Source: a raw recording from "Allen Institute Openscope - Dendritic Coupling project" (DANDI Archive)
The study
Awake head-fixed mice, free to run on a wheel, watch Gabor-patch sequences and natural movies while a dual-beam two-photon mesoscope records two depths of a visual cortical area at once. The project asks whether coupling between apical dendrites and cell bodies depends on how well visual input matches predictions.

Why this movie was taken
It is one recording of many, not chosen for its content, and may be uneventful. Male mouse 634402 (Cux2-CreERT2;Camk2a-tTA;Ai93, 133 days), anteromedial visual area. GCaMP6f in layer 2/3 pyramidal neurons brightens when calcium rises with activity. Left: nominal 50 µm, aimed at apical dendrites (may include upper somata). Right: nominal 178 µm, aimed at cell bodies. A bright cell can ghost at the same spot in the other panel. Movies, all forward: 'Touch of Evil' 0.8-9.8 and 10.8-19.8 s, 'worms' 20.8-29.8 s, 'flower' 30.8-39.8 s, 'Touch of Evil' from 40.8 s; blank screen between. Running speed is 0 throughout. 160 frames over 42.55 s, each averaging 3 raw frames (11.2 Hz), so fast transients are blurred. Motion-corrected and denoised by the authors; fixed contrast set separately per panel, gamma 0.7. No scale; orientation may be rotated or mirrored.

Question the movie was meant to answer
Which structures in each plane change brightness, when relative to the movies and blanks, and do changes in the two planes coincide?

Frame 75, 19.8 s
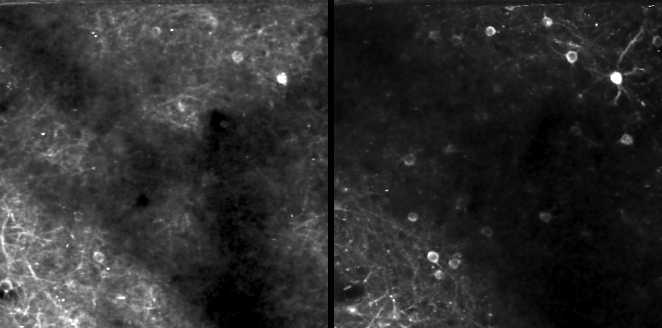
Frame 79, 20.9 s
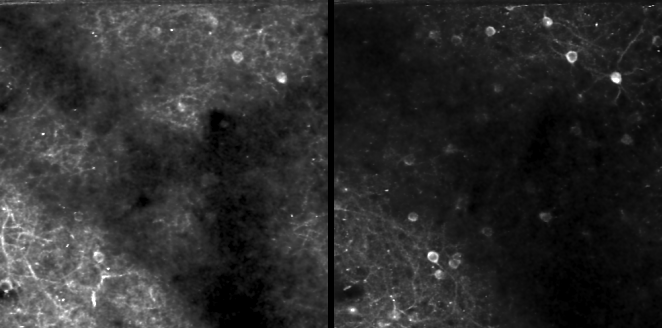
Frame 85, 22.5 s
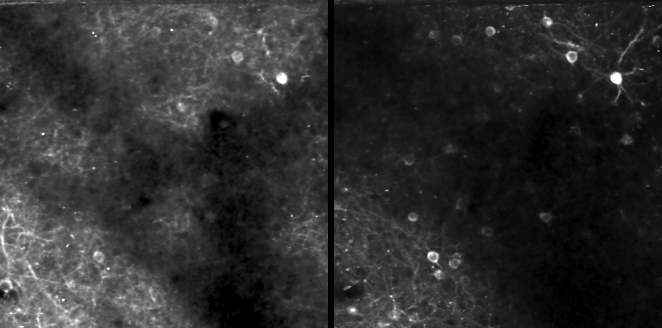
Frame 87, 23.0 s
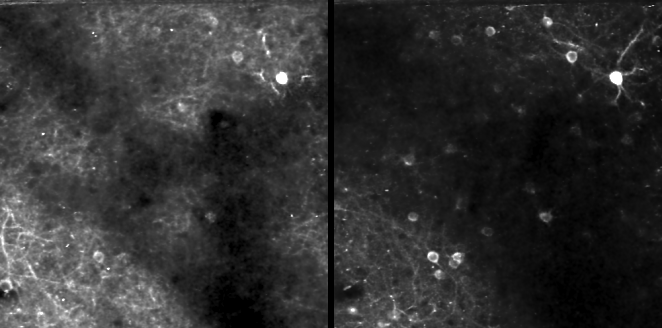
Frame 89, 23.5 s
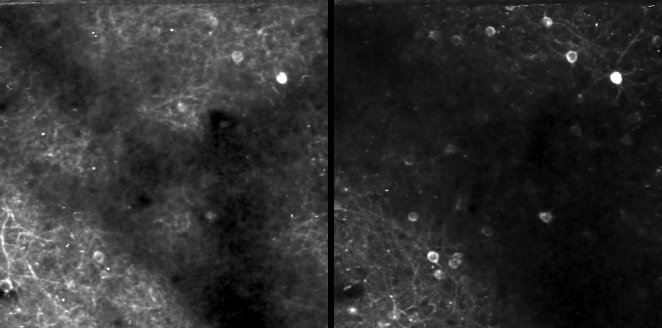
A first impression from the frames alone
A neuron silent after the first two movie onsets bursts 1.5-1.7 s into each of the next three, different movies. Seen: strong bursts at 22.5, 32.4 and 42.3 s, 1.5-1.7 s into 'worms', 'flower' and the third 'Touch of Evil', with none at this latency after the onsets at 0.8 and 10.8 s. The clips differ, and the same clip gave no burst twice and a burst once, so clip content alone does not explain it. Inference: the cell may have acquired a delayed transition signal after the first change of movie identity. It may also follow a roughly 10 s internal rhythm (arousal, infraslow activity) that happens to match the 10 s stimulus cycle, which this design cannot separate. Three events in one cell, so the cause is open.

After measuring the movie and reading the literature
Neuron fires at matching times in different movies
One mouse visual-cortex cell, quiet through almost two showings of a movie clip, then fired near clip ends and again about 1.6 seconds into each of the next three clips, but it woke up before the clip changed and only three such cycles were recorded, so the cause is open.

What cannot be tested comes first: there is no whole-session trace, pupil, face video or clip imagery here, so the cause is untested.

The observation holds for 1 cell and 3 of 5 onsets. A deep-plane pyramidal cell with radiating branches stays flat for 19 s, through two onsets of 'Touch of Evil'. It then bursts 1.56, 1.55 and 1.51 s after the onsets of 'worms', 'flower' and a third 'Touch of Evil' (soma half-rise). The bursts fill its deep branches, and offset dendrite stretches in the shallow plane rise too. The soma saturates, but the apical branch never does and gives similar times.

The description omits half of the pattern. The cell also fires at 3 of 4 clip ends, at 19.67, 29.78 and weakly 39.74 s. The first of these comes before 'worms' appears. That contradicts the idea that the cell acquired a signal after the first change of movie: whatever switched it on happened at the end of a repeated clip. Denoising and three-frame averaging leave open whether these bursts precede or follow the offset.

The cell is not entirely alone. Distant tissue covaries with it in both planes beyond shifted controls (p=0.007 deep, 0.02 shallow), and two silent cells join at 19.5-19.8 s. I favour a change of gain plus stimulus-timed drive. Against this, distant tissue barely rises at the third 'Touch of Evil', the two cells do not follow every later burst, and most other cells are uncorrelated with it. Zero wheel speed does not exclude small movements.

The pattern repeats in 0 of 5 other movies. In the same field nine days later the likely same cell is dim and shows no onset bursts, though focus may differ. Another cell there fires 4.79-4.92 s after 5 of 5 onsets. It appears to be the cell that in the main movie fired at 5.36 and 5.52 s into 'Touch of Evil' only; its soma and process covary at r=0.90 and 0.85 in the two sessions. Area LM gave 0 of 34 such peaks, and the Gabor recording 0 of 24. Movies with two clips cannot test this.

Three cycles chosen after the fact cannot separate rhythm, gain change and time-since-transition. The 42 s excerpt could make a rule appear where the session has none.

No source paper was found. Nearest opened work shows sparse, time-precise movie episodes with unstable gain (PMC8397750) and intrinsic elapsed-time signals in visual cortex (PMC13496207). What remains new is one cell with one latency across three clips: modest.

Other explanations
1. Slow internal rhythm of about 10 s, or entrainment to the 10 s schedule (about 20%, inference). For: the pairs recur every 10 s and begin with no visible external change. Against: phase holds within 0.05-0.15 s for three cycles, tighter than I would expect of an infraslow rhythm. The Gabor movie gives 0 of 24 locked peaks, but it is another mouse, so a weak control.
2. Clip-independent time-since-transition signal (about 12%, inference). For: three clips, one latency; another cell in the same field at 4.79-4.92 s in 5 of 5 trials of rec_15984092. Against: the target is silent on 2 of 5 onsets; that other cell in the main movie fired at 5.36 and 5.52 s only in the two full 'Touch of Evil' showings, not in 'worms' or 'flower'; 0 of 34 peaks in rec_15984050.
3. Signal acquired after the first change of movie identity, as the reader proposed (about 5%). Against: firing began at 19.67 s, before the change at 20.8 s.
4. Fixed clip content at constant gain (about 5%). Against: the same clip gave no burst twice, then a burst.
5. Artefact of imaging or processing (under 5%). Saturation, drift or crosstalk do not explain a burst that fills unsaturated deep branches and offset shallow stretches. Denoising and 3-frame averaging can shift or smear onsets by about a frame; they cannot create a 2.6 s pairing, but they leave undecided whether the end-of-clip bursts precede or follow the offset. The 42 s excerpt could have produced the apparent rule: five onsets out of a whole session.

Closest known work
Nearest, PMC8397750 (opened, passages): V1 layer 2/3 cells respond to a repeated natural clip in sparse episodes precise in time but varying in gain. Same: sparse timed bursts that may be missing on some showings. Different: V1, gain change across weeks, one clip, no equal latency across clips. Left as new: one AM cell with one latency over three clips, after silence on two showings.
PMC13496207 (opened, passages): passive mice; cells in medial visual and parietal cortex carry elapsed time through intrinsic kinetics, not learned prediction. Different: ramps over 0.5-2.5 s intervals after brief audiovisual stimuli, not abrupt bursts in long movies.
PMC10849505 (opened, passages): V1 layer 2/3 activity at learned stimulus times and in grey periods. Different: 250 ms gratings, days of training.
PMC9905016 (not opened, abstract): sound-evoked V1 activity predicted by small body movements; a lead for the movement account. Different: sounds.
PMC9481246 (not opened, abstract): arousal may contribute to changing responses across repeats; a lead only.

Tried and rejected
Saturation as the source of timing: the apical branch never saturates and gives similar times. A global brightness jump alone: deep-plane field mean changes by about 10-20 units against over 1600 in the soma. An early population rise common to 'worms' and 'flower' in other animals: distant-field changes stay under 4 noise units in rec_15985511 and rec_15984742. Target bursting after onsets nine days later: not seen. An exclusive 'movie-change' group: (124,253) rises 2.22 and 2.12 s into 'worms' and 'flower' but also 2.41 s into the first 'Touch of Evil'. The 10 s fold scan of a check (17/40 peaks at p<0.05 in main, 9/36, 5/34, 3/40, 1/6, and 0/24 in Gabor) is not used as evidence for clip independence, because repeated clips also produce locking.

